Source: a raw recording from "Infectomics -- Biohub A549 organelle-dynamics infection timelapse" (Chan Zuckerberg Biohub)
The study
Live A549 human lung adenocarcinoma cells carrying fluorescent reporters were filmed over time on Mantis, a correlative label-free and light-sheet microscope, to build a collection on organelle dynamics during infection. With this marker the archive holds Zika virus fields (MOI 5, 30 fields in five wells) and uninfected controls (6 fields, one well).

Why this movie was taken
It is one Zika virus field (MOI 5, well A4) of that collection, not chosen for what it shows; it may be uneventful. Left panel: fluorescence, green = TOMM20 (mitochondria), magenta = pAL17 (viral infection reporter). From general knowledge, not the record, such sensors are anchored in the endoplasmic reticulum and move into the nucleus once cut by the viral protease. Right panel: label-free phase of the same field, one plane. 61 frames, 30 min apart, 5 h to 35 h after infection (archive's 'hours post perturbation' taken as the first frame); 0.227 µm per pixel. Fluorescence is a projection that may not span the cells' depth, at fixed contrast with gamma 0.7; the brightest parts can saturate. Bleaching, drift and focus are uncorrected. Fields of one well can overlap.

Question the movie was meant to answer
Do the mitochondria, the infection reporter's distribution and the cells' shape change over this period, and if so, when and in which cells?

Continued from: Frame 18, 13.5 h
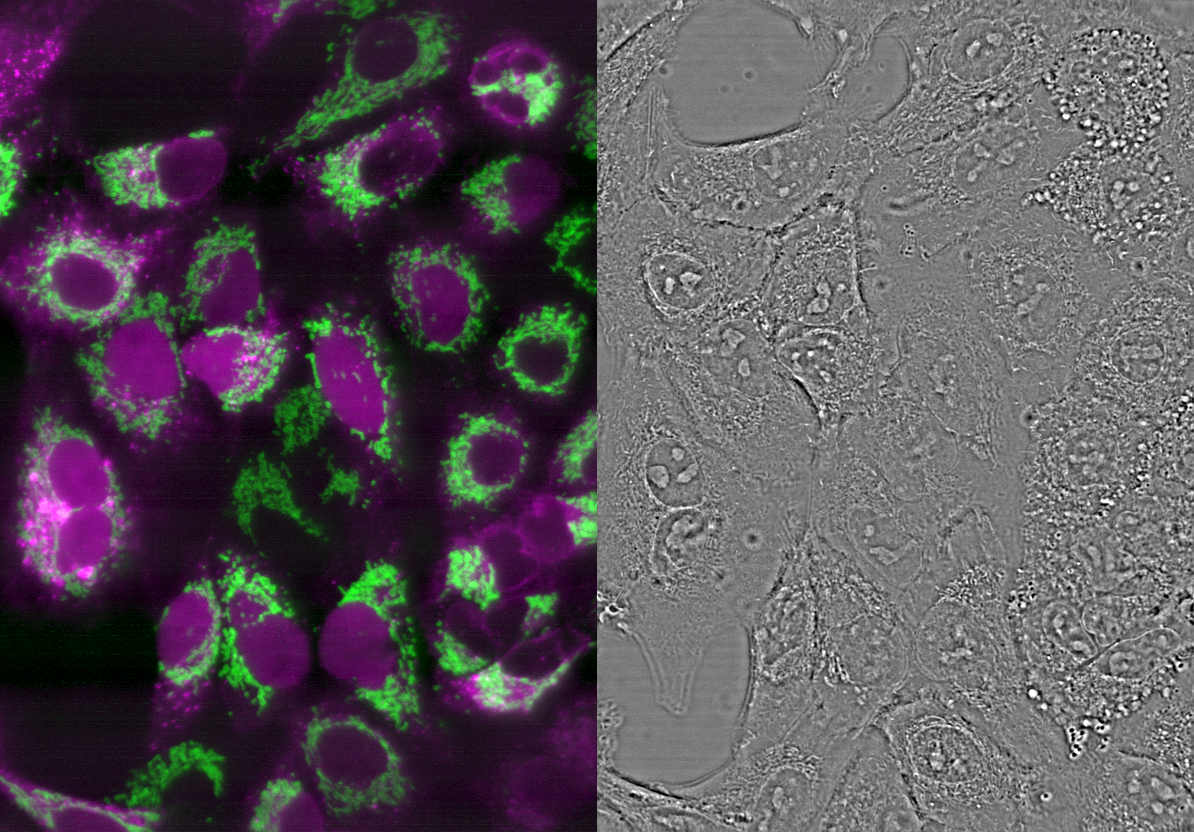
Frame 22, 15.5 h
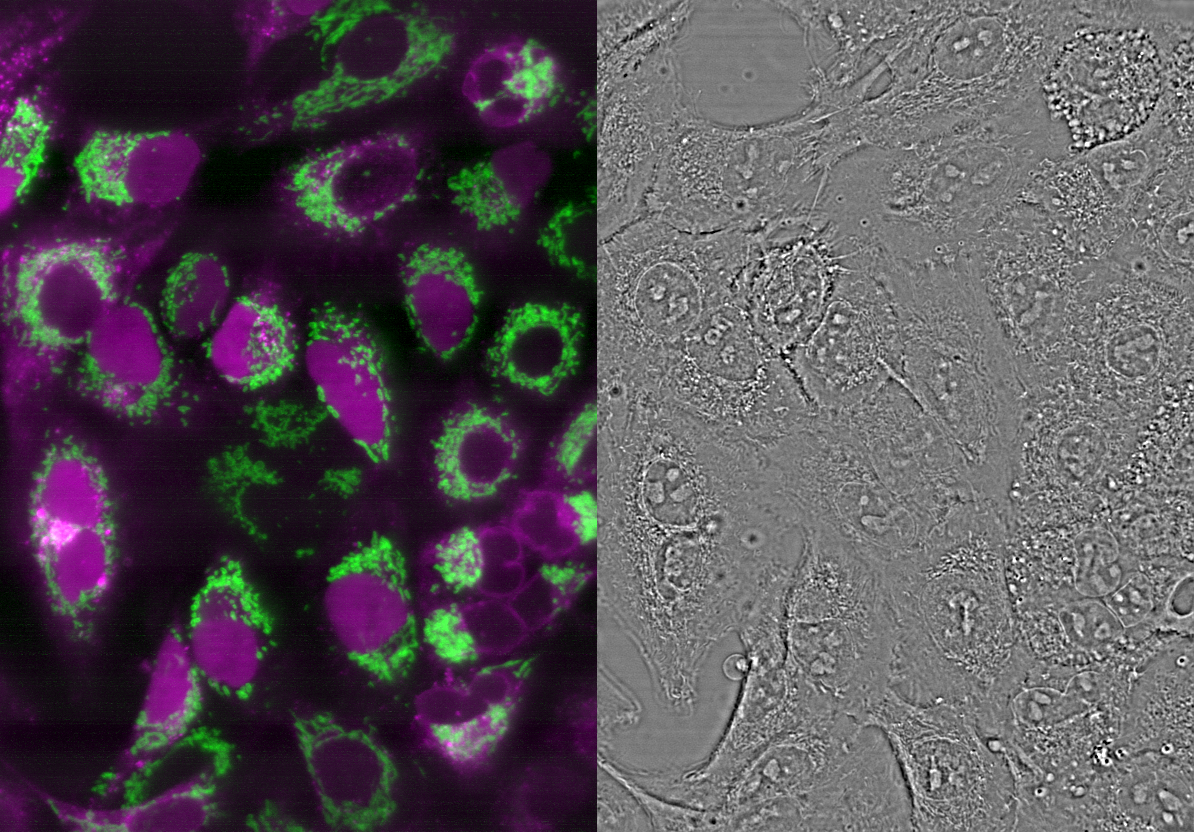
The cells divide into two reporter states. Around the centre and lower gap, pAL17 keeps draining from the cytoplasm while nuclei stay bright, so the right-edge cell's nucleus holds about 2.5 times the cytoplasmic signal by 15.5 h. At the upper left, a daughter of the 10.0 h division, clearly darker in the nucleus until 14.5 h, begins to fill by 15.5 h without dividing again. Protease activity therefore probably starts hours apart in neighbouring cells.

The lower-right cells stay unfilled: pAL17 outlines their dim nuclei, as expected of uncleaved reporter in the ER-continuous nuclear envelope. In the presumed daughters there, mitochondria draw in by 14.0 h, and by 15.5 h each cell holds a dense clump beside its nucleus. Microtubule motors gathering organelles toward the centrosome after division would explain this without virus.

In the central cluster, the upper cell contracts from 14.5 h, leaving retraction fibres, yet keeps nuclear pAL17, so any mitotic entry precedes envelope breakdown. Cells along the lower gap stretch and slide past each other, while the small upper opening seals. The upper vesicle-filled cell stays rounded, its mitochondria now gathered on one side.

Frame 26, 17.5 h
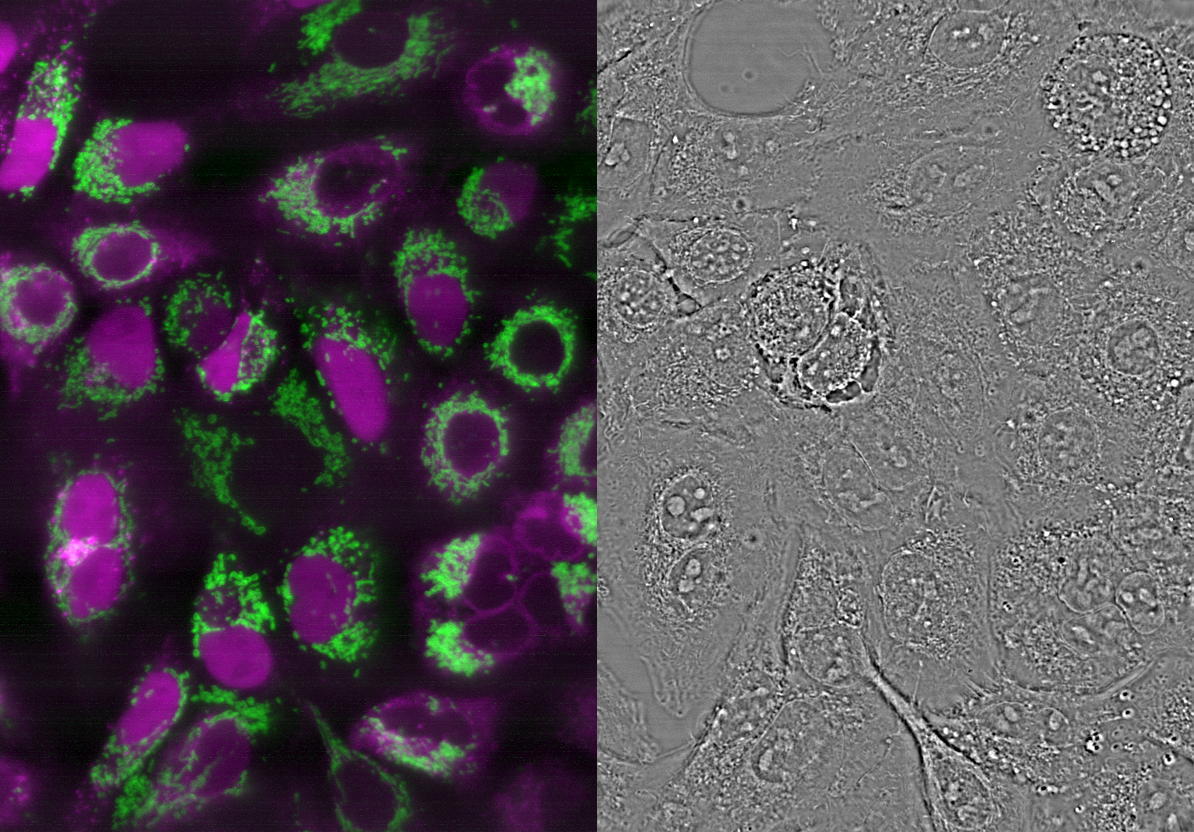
PAL17 keeps moving into nuclei while other cells divide normally. The upper-left daughter fills fast: its nucleus passes its cytoplasm by 16.5 h and is about twice as bright by 17.5 h, and a neighbour at the field edge is brighter still. In the right-edge cell the cytoplasm is now almost empty of reporter. This sustained, division-free transfer fits protease release and import.

By contrast, the left-hand cell with ringed mitochondria disrupts that ring at 16.5 h, becomes two blebbing daughters by 17.0 h, and by 17.5 h both have mitochondria around nuclei no brighter than the cytoplasm, as after any mitosis.

In the central cluster, the contracted upper cell did not enter an evident mitosis: its retraction fibres vanish by 16.0 h and two nuclei remain. It rounds up together with its neighbour, whose pAL17-filled nucleus is squeezed into a wedge against a mitochondrial patch. Clefts surround the pair at 17.5 h, so tight overlap or one cell enclosing the other is possible.

The lower-right mitochondrial clumps persist beside unfilled nuclei, so they need no protease activity. In a lower-gap cell with a filled nucleus, the nucleus slides out of its mitochondrial field, leaving a mitochondria-poor zone, perhaps a centrosome-Golgi region or viral membranes.

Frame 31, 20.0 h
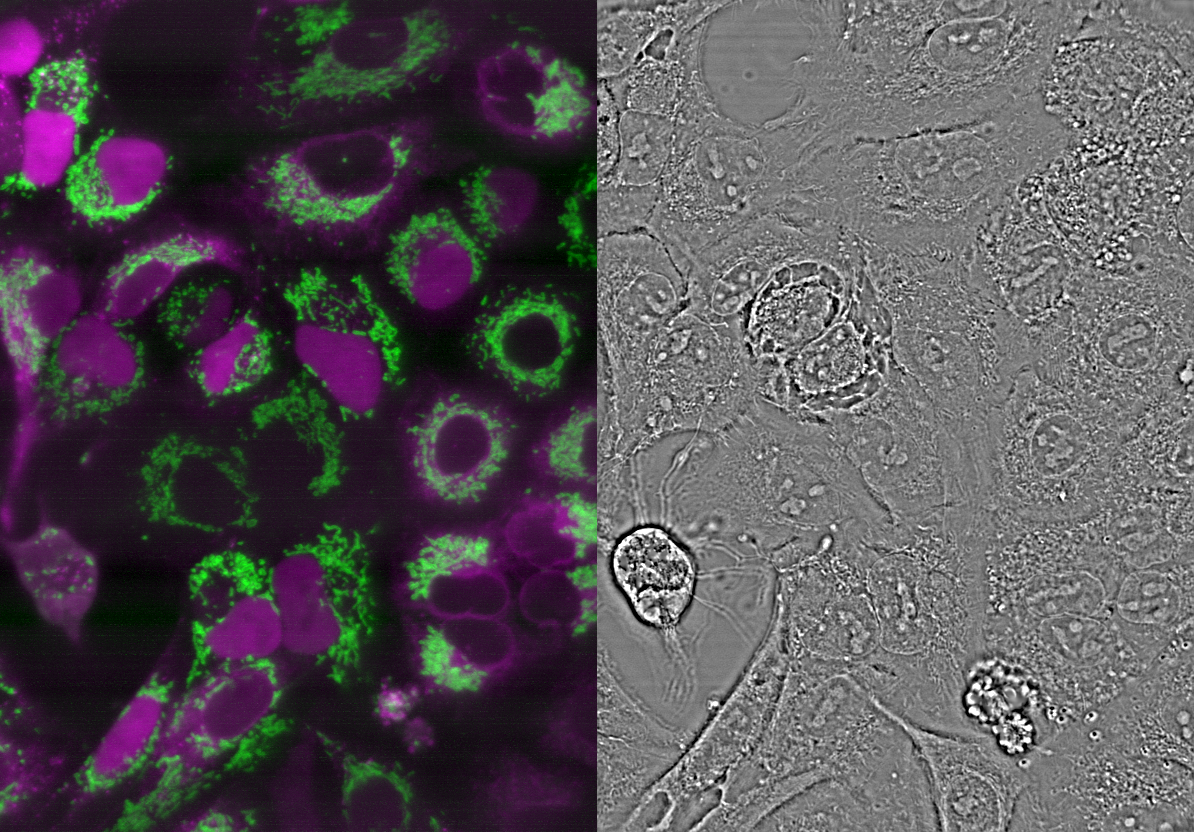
Two cells now die, the first clear deaths in this field. The left-hand cell with paired nuclei, both filled with pAL17 since about 13 h, blebs violently by 18.0 h, sheds fragments at 18.5 h and retracts into spikes at 19.0 h. By 20.0 h it is a smooth, refractile body on thin fibres, with scattered TOMM20 dots and pAL17 spread throughout, so its nuclear boundaries have failed. A cell below the clumped lower-right pair, its pAL17 still mostly cytoplasmic, turns into a blebbing cluster at 19.5 h and shrinks to fragments. Apoptosis probably drives both, through caspases and actomyosin contraction. The first fits late infection; the second shows that a cell can die without visible reporter release, so stress or imaging cannot be excluded.

In the lower-gap cell, mitochondria now ring the clear juxtanuclear zone, and several filled nuclei, including its neighbour's, become flattened or concave beside their mitochondria. Zika replication membranes cluster on one side of the nucleus in A549 cells [PMC13288479] and could press on it, but crowding could too. The upper-left nuclei go on brightening. Survivors keep threadlike mitochondria, whether their nuclei are filled or dark.

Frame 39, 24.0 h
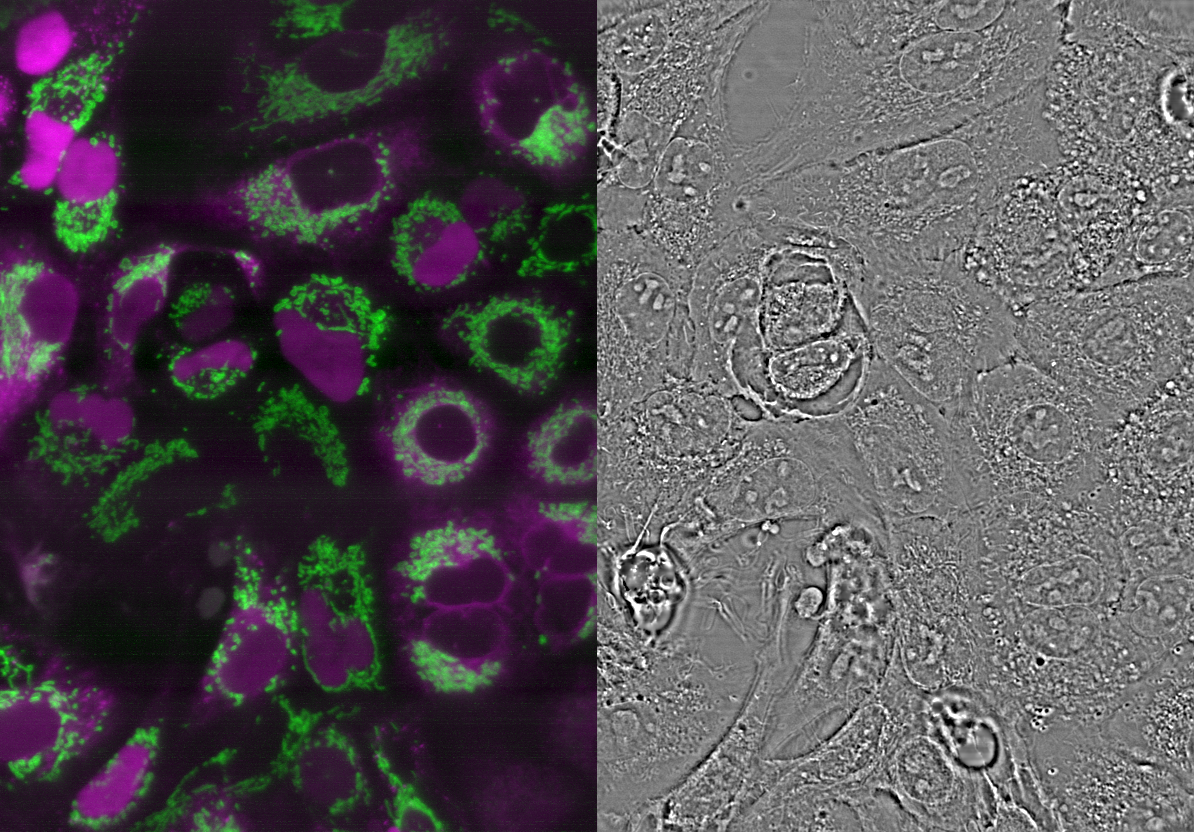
A third cell dies, and its neighbours' nuclei deform further. The lower-gap cell whose mitochondria ringed a clear juxtanuclear zone, with a pAL17-filled nucleus, blebs by 20.5 h, its nucleus shrinking beside clumped mitochondria; by 21.5 h only dim fragments remain. This speed fits apoptosis. Reporter release hours earlier makes infection a likely cause, though one death cannot establish it. The two earlier corpses lose most TOMM20 and pAL17 signal from about 22.0 h, probably as their membranes leak.

The dead cell's right-hand neighbour deepens its nuclear indentation under a mitochondrial cap by 24.0 h, although space opened beside it, which weakens crowding as the cause. A left-hand nucleus also becomes notched. Both are strongly pAL17-filled over an almost empty cytoplasm, so ER remodelling by virus is plausible, but uninfected nuclei can also flatten or become concave beside one-sided mitochondria. The cell below moves into the space, its mitochondria shortening into dots and rods, possibly early fragmentation.

In the upper-left group, nuclear pAL17 keeps climbing, while the right-hand cells' nuclei stay dark. In the central cluster, two compact cells now sit within shared clefts, flanked by a thin, curved neighbour, favouring entosis-like enclosure over simple overlap.

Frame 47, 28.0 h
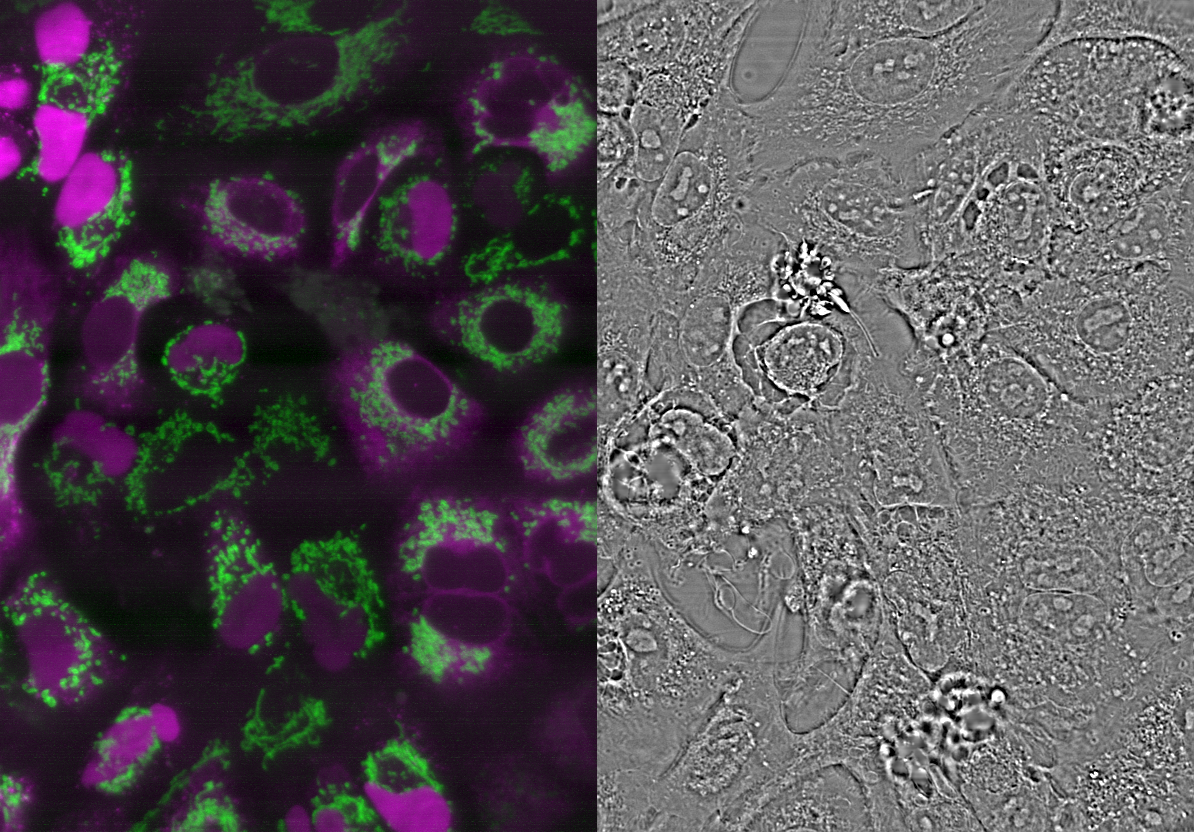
Cell death spreads while the cell cycle continues elsewhere. Beside the central cluster, the cell with a mitochondrial cap over an indented, pAL17-filled nucleus contracts by 26.5 h. TOMM20 turns to diffuse haze around a rounded nucleus, and by 27.5 h nuclear pAL17 is gone, so its membranes have probably ruptured, whether by lytic death or late apoptosis. In the cluster, the curved neighbour's upper rim retracts by 25.5 h; the upper enclosed cell blebs and is debris by 27.5 h, while the lower survives. A pAL17-poor cell near the bottom also becomes blebbing fragments from 26.5 h. Death thus reaches cells with strong, weak and little nuclear reporter, so it does not simply follow visible release.

The spread cell above the cluster, its nucleus still dark, contracts onto retraction fibres at 26.5 h and is replaced by two smaller cells at 27.5 h, probably daughters.

In the upper-left group, a nucleus that began filling at about 15.5 h brightens further, to more than four times its cytoplasm. A signal that rises against the field's general fading fits continued protease release, with continued reporter synthesis feeding it.

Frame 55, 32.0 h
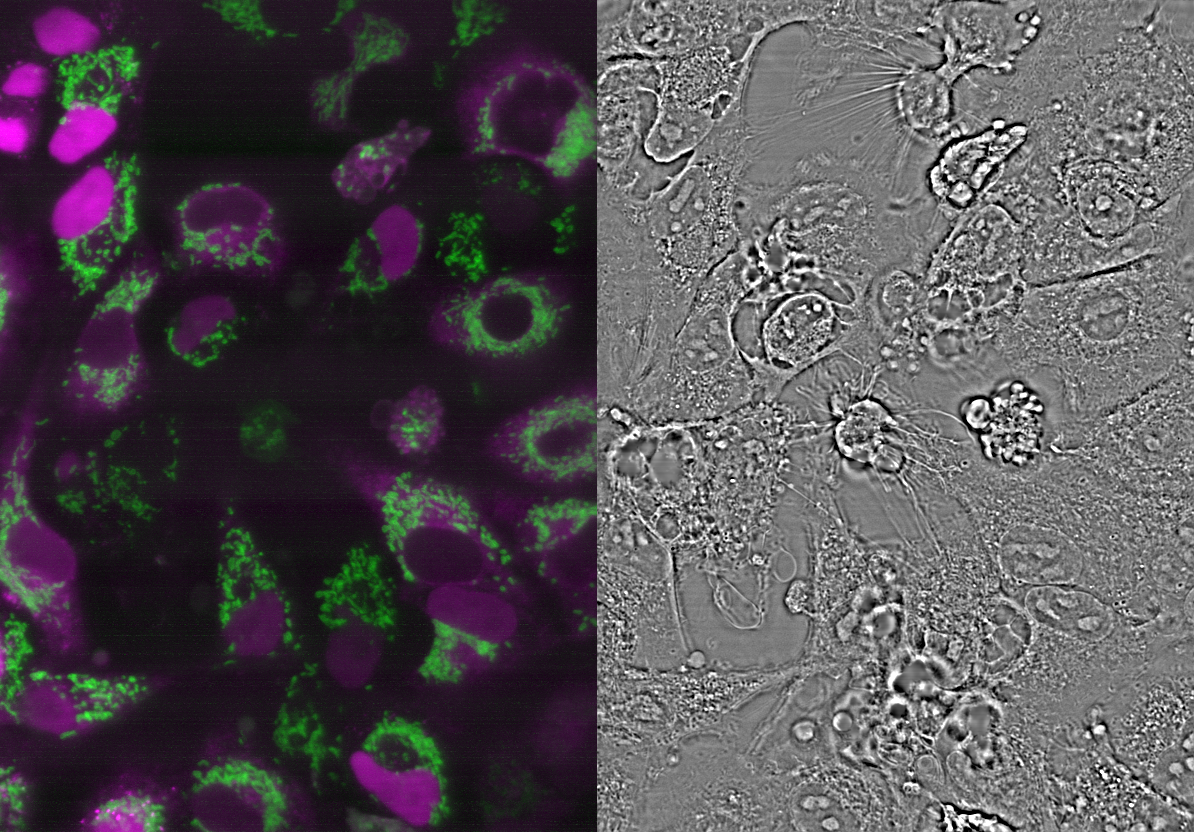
Cell death accelerates, and a late wave of reporter release begins at the right. The cell with a bright nucleus near the bottom collapses by 29.5 h, leaving pAL17 fragments. Between 30.5 and 31.5 h the slender cell above the central cluster and the broad one to the cluster's right also shrink into blebbing bodies, probably by apoptosis, although both nuclei were still darker than the cytoplasm. A pAL17-negative central cell contracts too. Its mitochondrial network becomes diffuse TOMM20 haze, favouring death over mitosis, so lack of reporter signal does not mean a cell is spared. The large cell at the top retracts onto long fibres by 32.0 h, but its fate is unresolved.

At the right, the lower cell of the stacked pair, dark until 29 h, doubles its nuclear pAL17 and overtakes its cytoplasm by 32.0 h, losing the sharp outline at its nuclear boundary, without dividing. Its upper neighbour stays dark. Release from the ER and nuclear import explain this best; the delay could reflect slow primary infection or virus from neighbours. Above the cluster, another nucleus becomes concave over pAL17-rich cytoplasm and short mitochondria, but remains darker than that cytoplasm. The upper-left nuclei stay intense and have levelled off.

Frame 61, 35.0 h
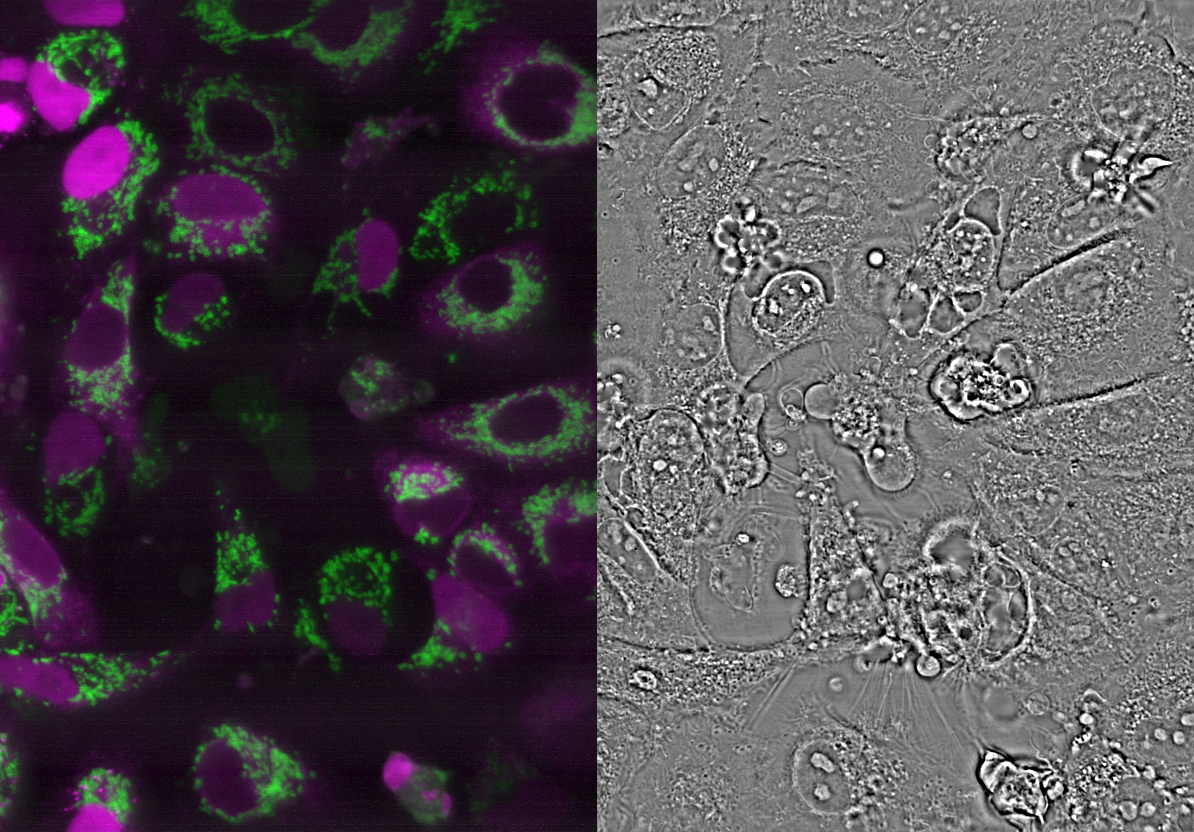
Death and proliferation run side by side to the end. The retracting cell at the top was dividing: by 32.5 h two flat daughters have threadlike mitochondria around pAL17-poor nuclei. The upper cell of the stacked pair rounds at 33.0 h and becomes two daughters by 34.5 h. Its lower neighbour's nucleus reaches about twice its cytoplasm without dividing, which strengthens the case for release there. Above the cluster, the indented nucleus overtakes its cytoplasm by 35.0 h, so cells are still converting late.

Near the bottom, a cell with an intensely pAL17-rich nucleus collapses into blebs by 33.0 h. An upper-right cell fragments too. The pAL17-negative central cell swells into smooth lobes of TOMM20 haze, confirming death, probably with membrane failure; a dim left-hand cell probably follows.

Nuclear gains began around 11 h near the gaps and deaths around 18 h. Survivors' mitochondria mostly stay threadlike or short rods. Uninfected cells filmed alike show no such sustained nuclear filling and few blebbing cells, so reporter release and much of the death are probably due to Zika, though not every death can be assigned to it.

